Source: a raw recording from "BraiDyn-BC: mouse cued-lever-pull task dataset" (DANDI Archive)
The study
25 water-restricted, head-fixed mice were trained over 15 sessions to pull a lever with the right forelimb within 1 s of a tone and hold it for a water drop, during wide-field cortical imaging. The collection was made to relate cortex-wide activity to movement and to behavioural change during learning.

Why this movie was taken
It is one of many task recordings, not chosen for its content: training day 8, awake female VGluT1-Cre::Ai162 mouse VG1-GC#119. GCaMP6s in excitatory neurons reports population calcium, not single cells. Dorsal cortex is seen through the intact skull: olfactory bulbs top, visual cortex bottom, left hemisphere left. Left panel: blue-excited fluorescence, fixed contrast. Right panel: blue minus violet dF/F against each pixel's 25th percentile in the clip, -5.1% (black) to +26.1% (white); some blood-flow signal remains on vessels. Nine raw frames are averaged per frame (about 0.3 s); 0-59.4 s, excerpted from a longer session. Spatial scale not recorded. Tones (0.2 s): 3.9 s (missed), 19.0 s (successful pull; water 19.4 s), 44.4 s (pull too short). Other pulls occur without a tone, in bouts starting at 5.5, 9.5, 14.5, 21.7, 23.8, 27.4, 30.5, 33.7, 37.2, 40.3, 48.6 and 55.1 s; licks accompany many. No behaviour video.

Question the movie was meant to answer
Does cortical activity change around tones, pulls, licks and water, and if so where and when?

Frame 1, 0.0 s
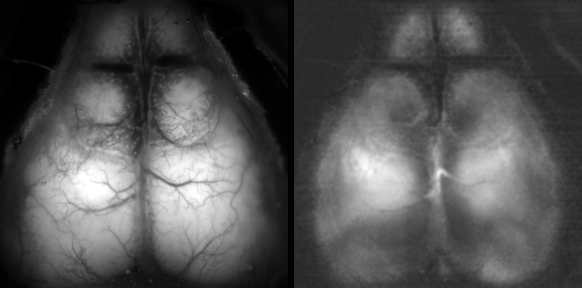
The dorsal cortex of an awake mouse is at work here, with both hemispheres, the midline sinus between them and the olfactory bulbs in front all visible through intact skull. Excitatory neurons carry GCaMP6s, so when a local population fires, calcium enters through voltage-gated channels and receptors and the pooled fluorescence rises, then decays over roughly a second. From other work, frontal motor areas help plan and release forelimb and tongue movements, somatosensory cortex receives touch and limb feedback, and retrosplenial and visual areas lie behind. The experiment asks how these areas respond as a thirsty, partly trained mouse hears tones, pulls with its right forelimb and licks.

The cortex is already active, with no tone or pull recorded, but the lick sensor registers tongue contacts as the clip opens. Calcium is highest in a broad, roughly mirror-symmetric territory over central sensorimotor cortex, probably limb and trunk areas, and stronger on the left (about 20% against 17%). Medial frontal patches and the retrosplenial strip are comparatively quiet, while the olfactory bulbs are moderately raised. Licking and the posture that goes with it are therefore likely drivers, perhaps with the tail of an earlier pull. The sharp signal along the midline sinus and its branch is probably residual blood flow, not neuronal firing.

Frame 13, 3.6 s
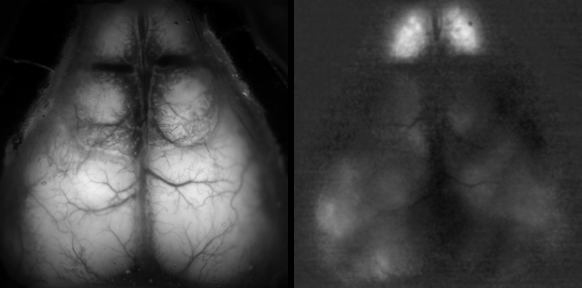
The sensorimotor cortex winds down before the tone, while the olfactory bulbs become strongly active. The paired central limb and trunk territories, active while the mouse licks until 1.6 s, hold most of their calcium until 2.1-2.4 s, then fade to near background by 3.6 s. As GCaMP6s clears over roughly a second, firing probably dropped soon after licking ended. No pull was recorded, so licking with its posture can engage limb cortex without the lever.

Both bulbs climb together, mainly between 1.8 and 2.4 s, and stay high. Mitral and tufted cells, which express VGluT1, are the likely source, perhaps driven by sniffing or an odour; respiration was not recorded, but in other head-fixed mice sniff timing predicts the pooled calcium of these cells (PMC3610170). Posterior visual cortex rises briefly around 2.4-2.7 s, more on the right, and then weakens, leaving modest patches in left visual and posterolateral cortex. Activity is thus redistributed rather than uniformly lost.

The midline sinus and its branches turn from raised to depressed, supporting a blood-flow origin; blood volume may also exaggerate the cortical decline.

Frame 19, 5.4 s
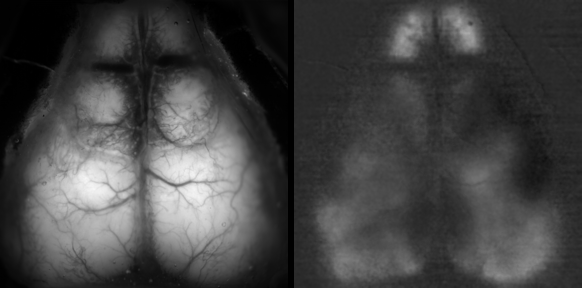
After the missed tone, the cortex shifts its activity to the back of both hemispheres, then begins to re-engage sensorimotor areas as the untimed pull bout starts. Excitatory populations in visual and posterolateral cortex are weak at 4.2 s, rise on both sides by 4.5 s, peak near 4.8 s and spread more evenly by 5.4 s. This lags the tone by several hundred milliseconds, slow for a primary auditory response, and a similar visual rise came before the tone, so arousal or spontaneous activity is as plausible as the sound. Frontal motor areas show only a faint, brief rise around the tone, consistent with no pull being released.

Right lateral cortex, probably whisker or face somatosensory, falls to its lowest near 5.1 s, through reduced firing or residual blood-flow signal. At 5.4 s calcium rises in central limb and trunk cortex, most focally on the right; this averaged frame includes the first pull and lick at 5.5 s. Because that side is ipsilateral to the pulling forelimb, posture or hindlimb movement may contribute. The bulbs fall by about a third within one frame of the tone and then hold a plateau, perhaps because sniffing changed.

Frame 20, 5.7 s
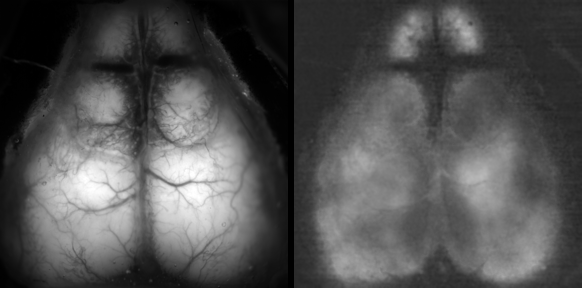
As the untimed pull bout begins at 5.5 s, excitatory activity spreads across most of dorsal cortex within about one averaged frame. Calcium climbs fastest in central sensorimotor cortex: the right limb and trunk focus already present at 5.4 s strengthens and extends backward and laterally, while the left side gains a broad rise with a more lateral peak, probably in forelimb somatosensory cortex. That left peak fits contralateral feedback or motor drive from the right forelimb, but the strong right focus suggests that posture, other limbs or licking also contribute.

Frontal motor cortex joins on both sides more weakly, and right lateral cortex partly recovers from its trough. Retrosplenial cortex stays relatively low, and the bulbs barely change, so this is not a uniform brightening. In other mouse studies, movement and arousal recruit cortex this widely. The rise probably combines both; 0.3 s averaging cannot show whether cortex led the pull.

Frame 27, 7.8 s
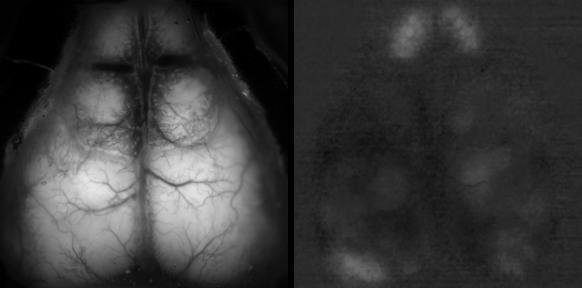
The pull-associated cortical activation peaks and then collapses, so this was a transient episode rather than a lasting rise in activity. Excitatory populations in frontal motor and lateral cortex strengthen on both sides by 6.0-6.6 s. The right central focus extends forward and laterally, peaking around 6.3-6.6 s, probably in forelimb somatosensory cortex. Since this hemisphere is ipsilateral to the pulling limb, bilateral forelimb use, posture or licking probably contributes.

Calcium falls steeply after 6.6 s, frontal and left sensorimotor areas dimming ahead of the right focus. By 7.8 s only faint limb and trunk remnants and a stronger left posterior visual patch remain. GCaMP6s decay implies that firing dropped sharply soon after the peak. Delayed blood inflow may deepen the fall: the central venous branch turns from raised to dark.

The bulbs dip at 6.0-6.6 s, recover by 7.2 s and then partly fade, so they are not simply following the cortex; altered sniffing is possible.

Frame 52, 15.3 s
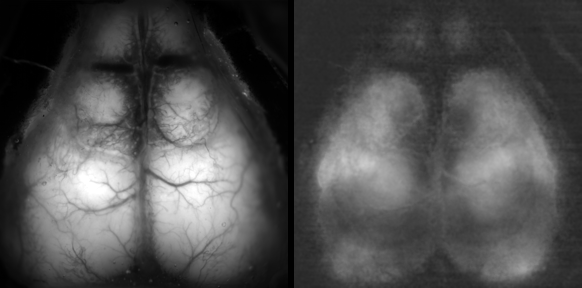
The cortex runs through two more cycles of quiet and widespread activation, each matching an untimed bout of pulling and licking, with medial and visual activity in between. At 8.1-8.4 s medial frontal and retrosplenial populations rise weakly while limb cortex sinks, and by 9.0 s almost everything lies below baseline. From 9.6 s, after the 9.5 s bout begins, frontal motor and sensorimotor cortex are active on both sides, strongest laterally by 10.2 s, probably in forelimb and face or mouth areas. The near symmetry argues against right-forelimb drive alone; licking, posture and arousal probably contribute. At 11.4 s, after pulling and licking stop but with body movement high, frontal activity has faded while right limb, trunk and posterolateral cortex and both bulbs are raised; by 12.9 s nearly all is quiet.

At 13.5 s left visual cortex bursts to about 16%, and at 13.8 s frontal cortex reaches about 10% on both sides while limb cortex stays below baseline. There is no tone, pull or lick and the body is still until 14 s, so visual input, spontaneous activity or preparation for the 14.5 s bout is likely. Frontal calcium has partly fallen by 14.1 s. By 15.3 s the 10.2 s pattern returns, now with visual cortex active. Raised midline veins at bout onset indicate some blood-flow contribution.

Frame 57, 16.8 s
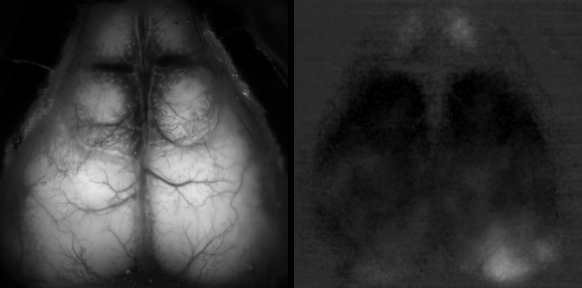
The cortex leaves the pull-associated state from front to back, as after the 5.5 s bout. Frontal motor populations dim by 15.6-15.9 s, while central limb and forelimb somatosensory cortex hold their calcium on both sides, then fade sharply by 16.2 s. Recorded pulling and licking both stopped at 15.2 s, so limb cortex outlasts these actions, probably through posture, late feedback and the slow decay of GCaMP6s. By 16.8 s frontal and lateral cortex lie below baseline, too far for GCaMP6s decay alone to explain; firing has probably fallen to an unusually low level, with delayed blood inflow deepening the drop. The central venous branches are no longer raised by 15.9 s, consistent with a vascular contribution.

Two regions escape this shutdown. Both olfactory bulbs climb to 15.9-16.2 s as the cortex falls, then decline, the left faster, perhaps reflecting a late change in sniffing. Right visual cortex strengthens until about 16.2 s and stays active, whereas the left has only a weak patch that fades. This one-sidedness argues against global arousal alone; visual input or spontaneous local activity is possible.

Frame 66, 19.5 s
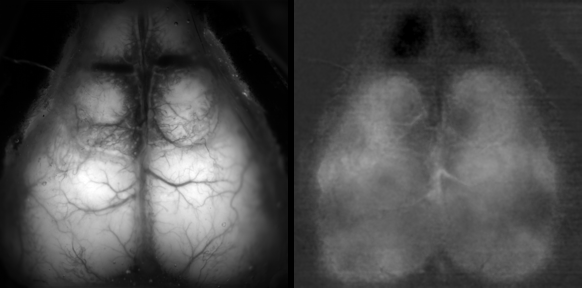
The cortex passes through a deep quiet phase, then re-engages in stages around the rewarded pull, starting at the front before the tone. Right visual activity is gone by 17.7 s and most lateral cortex stays below baseline. From 18.3 s, and clearly at 18.6 s, paired anterolateral frontal populations switch on while sensorimotor cortex is still low, and medial posterior cortex, probably retrosplenial, rises modestly. No pull or lick is recorded until 19.3 s; in other mouse studies this frontal region supports motor planning (PMC7617973), so the mouse was probably preparing to act. The tone may therefore have met a ready cortex.

Visual and posterolateral cortex flare to about 20% on the left and 13% on the right in the frame spanning the 19.0 s tone (18.9-19.2 s). That is very early for a slow indicator, and left visual cortex also burst at 13.5 s without a tone, so the sound need not be the cause. By 19.2 s visual activity is already falling while frontal and then limb cortex rise as the pull begins, and by 19.5 s, around water delivery, limb and face sensorimotor cortex is active on both sides, fitting pull feedback and licking.

The bulbs fall below baseline from about 17.4 s and stay low, perhaps through altered sniffing. Raised midline veins from 19.2 s again indicate some blood-flow contribution.

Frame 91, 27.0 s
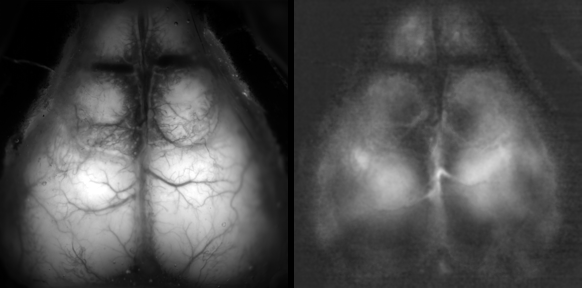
After the reward, the cortex concentrates its activity in sensorimotor areas and largely stays engaged. By 20.7 s the diffuse tone- and pull-related pattern has given way to strong calcium in limb and trunk cortex on both sides, highest on the right, while most visual cortex is quiet. Pulling stopped at 20.2 s but licking continues to 21.9 s, so drinking and its posture, rather than the lever, probably sustain this peak. The left focus becomes dominant at 21.9 s, just after the 21.7 s bout begins, which fits right-forelimb drive or feedback, though the signal remains bilateral.

Activity fades to a low at 23.7 s, then returns with frontal recruitment by 24.0 s, after the 23.8 s bout begins. It persists at 25.8 and 27.0 s although pulling ended at 24.9 s; licking is recorded throughout and body movement is above average, so licking again appears enough to keep limb cortex active. Central veins are raised at 24.6 s but not at 25.8 s, although cortical activity is similar, so blood flow alone cannot explain it.

The bulbs rise to about 23.1 s as limb cortex fades and rise again by 27.0 s while it is active, so they do not simply mirror it; sniffing may be involved.

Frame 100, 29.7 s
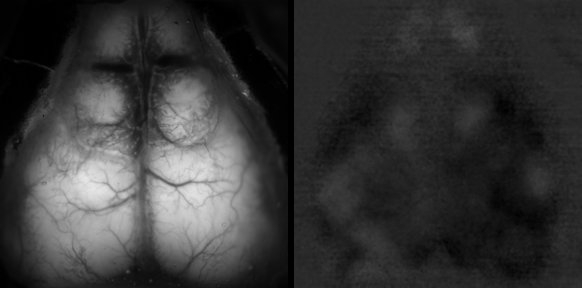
The cortex sustains its sensorimotor state through the 27.4 s pull bout, then shuts down almost everywhere. Limb and trunk cortex stays strongly active on both sides from 27.6 to 28.2 s, with a right lateral focus, probably forelimb cortex, especially strong. The midline veins lose their raised signal by 27.9 s while this activity persists, so it is mainly neuronal.

As frontal and limb activity weakens, activity lingers farther back: right posterior visual cortex is raised from 27.6 s, and a left posterolateral focus stands out at 28.8 s, perhaps sensory feedback or spontaneous activity. Both bulbs also stay high to 28.8 s. Most cortex then falls to or below baseline by 29.4 s, too steeply for GCaMP6s decay alone; reduced firing and delayed blood inflow probably combine.

At 29.7 s faint paired medial frontal patches emerge, about 0.8 s before the next bout. They could reflect early motor preparation, but lie more medially than the 18.6 s pre-tone activity and are very weak.

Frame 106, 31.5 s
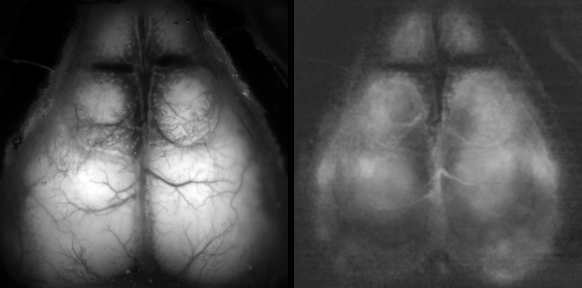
The cortex moves from preparing to executing a pull, starting in medial frontal cortex. The paired patches faintly active at 29.7 s strengthen at 30.0 s and again in the 30.3 s frame, which includes the start of the 30.5 s bout, while lateral sensorimotor cortex stays below baseline. No lick is recorded before 30.5 s, so this weak build-up supports early motor preparation, probably in secondary motor cortex, although other unrecorded movement remains possible. The veins are not raised yet, so it is probably neuronal.

By 30.6 s activity spans frontal cortex, then engages lateral foci, probably face or whisker cortex, at 30.9 s and limb cortex on both sides by 31.2-31.5 s. The medial sites that led are now dimmer than their surroundings, as if handing over to motor and feedback areas. Right visual cortex also strengthens, and the bulbs join only at 31.5 s.

The sinus and its branches jump within one averaged frame, without any matching sideways shift of the brain, so movement-related venous pressure is a likely cause and may inflate the first broad rise.

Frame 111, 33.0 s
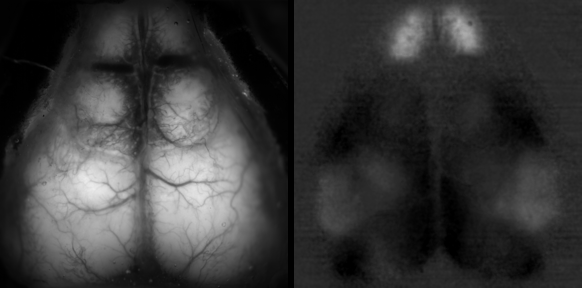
The cortex peaks late in the pull episode, then shuts down from front to back while a separate lateral activation emerges. Frontal and limb populations strengthen on both sides at 31.8 s, just as the venous signal vanishes, so this peak is mainly neuronal. Frontal activity fades by 32.4 s, whereas limb cortex, especially on the left, holds calcium longer, again consistent with feedback outlasting motor drive. Right visual cortex fades after 32.4 s.

Activity then moves laterally. Right lateral cortex, low at 32.1-32.4 s, rises as an oblique posterolateral band at 32.7 s and a broader lateral patch at 33.0 s, with a weaker left counterpart. This is probably whisker cortex and its posterior neighbours. Both bulbs climb through the cortical collapse and stay high; in other rodent studies sniffing and whisking are coupled, so the mouse may be exploring.

Anterolateral, retrosplenial and lateral visual cortex fall below baseline, probably through reduced firing plus delayed blood inflow.

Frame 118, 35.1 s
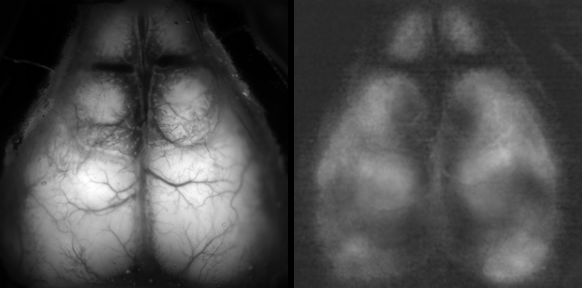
The cortex falls almost silent, then re-enters the widespread pull state around the 33.7 s bout. The lateral, probably whisker-related, activity fades by 33.3-33.6 s, so it was brief. By 34.2 s excitatory populations are active on both sides in anterolateral frontal, limb and lateral cortex, probably including face areas. They strengthen to 34.8-35.1 s, with the right forelimb region and right visual cortex especially high. This again suggests that licking, posture or arousal adds to right-forelimb drive.

Medial frontal cortex stays comparatively low and shows no clear paired build-up beforehand, so the preparation-like lead before the 30.5 s bout is not a fixed requirement for pulling.

The midline veins begin rising at 33.6 s, the frame in which the lever first moves, while cortex is still quiet; with no sideways brain shift to match, movement-related venous pressure is more likely than activity-evoked blood flow. They largely fade by 35.1 s as cortical calcium remains high, so that activity is mainly neuronal.

The bulbs decline from 33.0 s, before the bout, to a low at 34.2 s, then partly recover, perhaps as sniffing slows and resumes.

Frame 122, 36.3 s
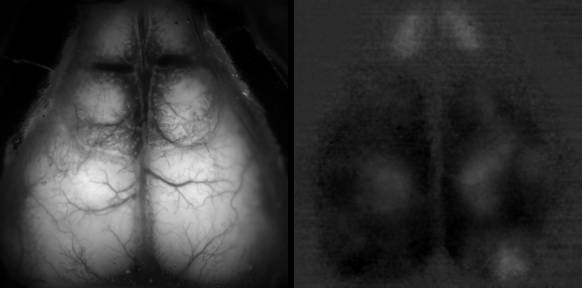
The cortex ends this pull episode with another staged shutdown, and the repetition suggests a consistent way of leaving the movement state. Right lateral cortex, probably whisker somatosensory, drops first and is below baseline by 35.7 s, while the neighbouring limb cortex is still active, so the decline is region-specific. Frontal and face-area populations fade next, mostly between 35.4 and 36.0 s. Limb and trunk cortex outlasts them on both sides, then weakens to remnants by 36.3 s, again fitting feedback or posture continuing after motor drive falls.

Much of the surrounding cortex ends below baseline, probably through reduced firing plus delayed blood inflow. The midline sinus stays near baseline, so it shows no matching drop.

Right visual cortex fades by 36.0 s, then a smaller patch re-brightens at 36.3 s as the rest quiets, favouring local or visual drive over global arousal. The bulbs strengthen at 35.4-35.7 s before declining, perhaps with a change in sniffing.

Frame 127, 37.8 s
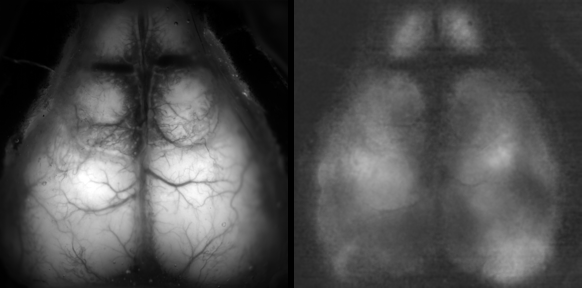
The cortex switches between two nearly complementary states, with a medial network active before the pull and limb sensorimotor cortex active during it. At 36.6 s, about 0.6 s before the 37.2 s bout and with no tone, excitatory populations in paired medial frontal cortex, probably secondary motor, jump from below baseline to high calcium within one averaged frame. Retrosplenial, lateral (probably whisker) and visual cortex join, while limb cortex stays low. This abrupt, symmetric onset suggests synchronous recruitment of linked areas. It strengthens the preparation-like pattern seen before 30.5 s, though an arousal shift or whisking could also produce it. The midline veins are not yet raised, favouring a neuronal origin.

The medial pattern fades through 36.9 s and becomes diffuse at 37.2 s, as the veins briefly rise. Limb cortex then builds on both sides to 37.8 s, with a right forelimb-region focus, and right visual cortex recovers after a dip. The bulbs reach the end of their decline at 36.6 s and climb back by 37.8 s, perhaps reflecting altered sniffing.

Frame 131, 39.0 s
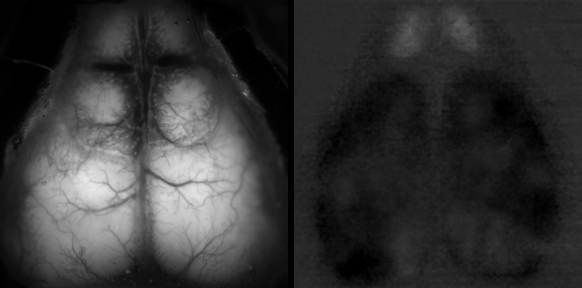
The cortex reaches its pull-related peak and then goes quiet almost everywhere within 0.9 s. At 38.1 s, excitatory populations are strongest in limb and trunk cortex on both sides and in right visual cortex, with both bulbs also peaking. Frontal and lateral areas drop to near baseline by 38.4 s, while limb and visual cortex hold on. By 38.7 s these are only remnants, and by 39.0 s they are nearly gone, so the front-to-back exit recurs. Motor drive probably ends before limb feedback, followed by a wider loss of arousal-related or thalamic input.

Visual cortex is uneven: the right stays highest, while the left lateral part sinks below baseline by 38.7 s beside a small persisting medial patch, favouring local drive.

The fall outpaces typical GCaMP6s decay, so delayed blood inflow probably contributes. Because baseline is each pixel's 25th percentile, values below it mean unusually low activity, not necessarily active suppression. The bulbs peak with limb cortex but fade about 0.3 s later, so they may follow the same action cycle with a delay, perhaps through sniffing.

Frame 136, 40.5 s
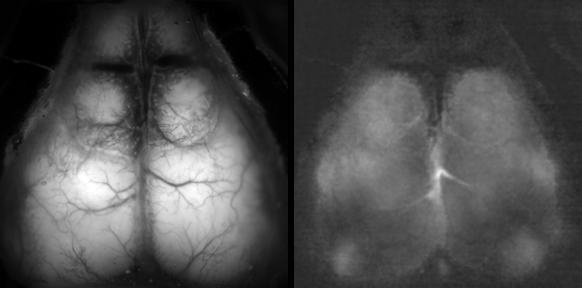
The cortex stays quiet for about a second, then enters the 40.3 s pull episode with frontal cortex leading limb cortex. During the quiet phase, limb and lateral cortex sink to their lowest around 39.6-39.9 s, while visual cortex shows faint, brief patches, on the right at 39.3 s and on both sides at 39.6 s, before fading. With no tone listed, this fits weak spontaneous or visually driven activity.

At 40.2 s, broad frontal populations switch on symmetrically, joined by retrosplenial cortex and two compact visual patches, while limb cortex remains low. This again resembles recruitment of a linked frontal-posterior network, but most of the averaged frame falls after pull onset, so preparation cannot be separated from execution. By 40.5 s activity reaches limb and lateral cortex, probably including face areas, on both sides, consistent with feedback, licking or arousal.

The veins rise with this onset, unlike at 36.6 s, so a vascular or movement effect may inflate it. The bulbs drop by 39.6 s, before the cortical rise, and are lowest at 40.2 s, perhaps as sniffing changes.

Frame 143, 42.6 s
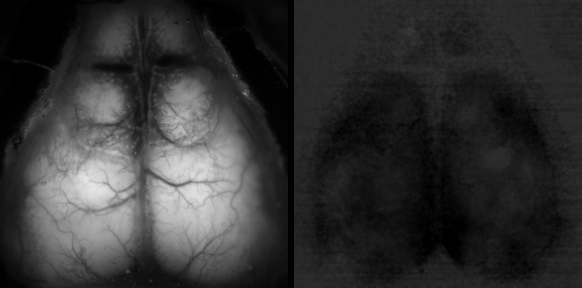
The cortex carries this pull episode from lateral to central sensorimotor areas, then shuts down completely. Excitatory populations in far lateral cortex on both sides, probably face or mouth areas, are strongest at 40.8-41.1 s, while licking is recorded (40.4-41.1 s). The peak then moves into forelimb, hindlimb and trunk cortex, strongest on the right at 41.4 s, as the lateral foci dim. This order, offset by only about a frame, fits licking or facial movement followed by limb and posture feedback after the pull ends at 40.8 s. The venous signal has largely gone by 41.4 s, so this peak is mainly neuronal. Visual cortex peaks last, at 41.7 s and more on the right.

The front-to-back exit recurs: frontal cortex is near baseline by 42.0 s while limb and visual cortex hold on, and by 42.6 s only a faint right forelimb remnant remains. Right visual cortex, which outlasted some earlier episodes, also goes quiet. Lower firing and delayed blood inflow probably both deepen the fall.

Both bulbs switch on at 41.1-41.4 s, stay high through the cortical collapse, then drop between 42.3 and 42.6 s, perhaps as a sniffing bout ends.

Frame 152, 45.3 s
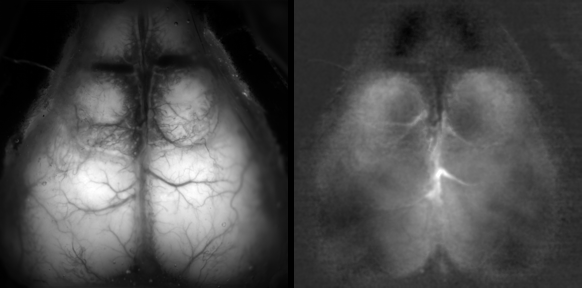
The cortex moves from silence through a visual burst to a strong frontal activation between the tone and the pull. A weak left visual patch at 43.2-43.5 s precedes an intense activation of visual and posterolateral cortex on both sides at 43.8 s, strongest on the left (about 25%), with medial frontal and retrosplenial cortex joining. It comes before the 44.4 s tone, with no lick or pull and body movement very low until 44 s, so visual input, an eye movement or arousal is more likely than a large body movement; it also weakens a tone-specific reading of earlier posterior rises. By 44.4 s the visual centres have collapsed, leaving a rim on the left, faster than GCaMP6s decay alone predicts.

At 44.7 s, after the tone, paired anterolateral frontal populations jump to about 25% from near baseline, and remain strong at 45.0 s, while limb cortex stays below baseline and retrosplenial cortex is raised. The first pull and lick are recorded only at 45.3 s and the veins are not yet raised, so this is probably neuronal preparation of a lick or pull, perhaps triggered by the tone; a single trial cannot show that. By 45.3 s, as the pull begins, activity is diffuse and frontally weaker, without a clear limb focus, and the veins jump, complicating that spread. The bulbs stay depressed, perhaps through altered sniffing.

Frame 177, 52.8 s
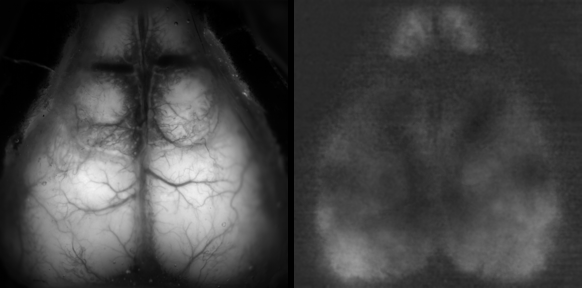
The cortex completes the response to the short-pull trial, shuts down, and repeats the cycle around the long 48.6 s bout before activity settles at the back. At 46.5 s, limb and trunk cortex is strongly active on both sides, with the venous signal reduced, so this is mainly neuronal. Lever pulling continues to 47.0 s although licking stopped at 45.9 s, so this late activity needs neither water nor tongue contact. Nearly all cortex is at or below baseline by 47.7-48.0 s, sparing a small right visual patch.

Frontal, lateral and limb populations then rise together at 48.3 s, within 0.3 s before the first recorded pull and with little venous change, so cortex may lead this movement. Frontal activity halves by 49.8 s, while limb cortex stays high to about 51 s and pulling lasts to 51.9 s. Frontal fading therefore need not mean that pulling has ended; frontal drive may matter more for starting than sustaining it. Left whisker or posterolateral cortex and both bulbs peak at 51.0-51.3 s, during high body movement. Visual cortex, raised since 49.8 s, peaks at 52.5 s, strongest on the left, after pulling ends and with the body nearly still, perhaps through visual input or spontaneous activity.

The bulbs dip at 49.2 s and follow limb cortex late, perhaps through sniffing.

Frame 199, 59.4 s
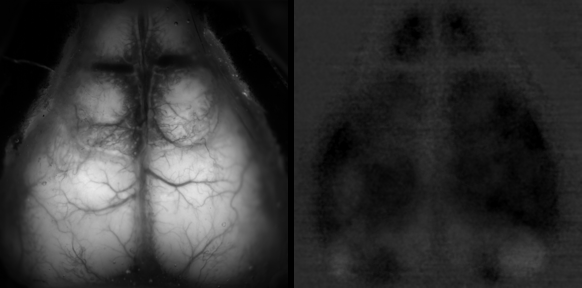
The cortex completes one more cycle of quiet, pull-related activation and shutdown around the 55.1 s bout. Posterior activity is gone by about 54.0 s, and at 54.9 s frontal cortex shows no clear lead, so visible preparation does not precede every pull. By 56.1 s, anterolateral frontal, limb and far lateral populations, probably including mouth areas, are strongly active on both sides, while medial frontal and visual cortex stay lower. Raised veins may inflate this peak.

Pulling and licking end by 56.0 s, but the load sensor reports strong body movement over 56-58 s. At 57.3 s frontal and much far lateral activity has faded, limb cortex persists and visual cortex is high with the veins dark, so this late phase is mainly neuronal and may reflect that body movement. Only left lateral and right visual remnants are clear at 58.2 s; by 59.4 s most cortex is below baseline.

The bulbs fall before the bout, rebound late and fall again. Over the clip they trail limb cortex by about 0.6 s, suggesting that sniffing is coordinated with the pull cycle. With three tones, movement explains cortical activity better than sound.

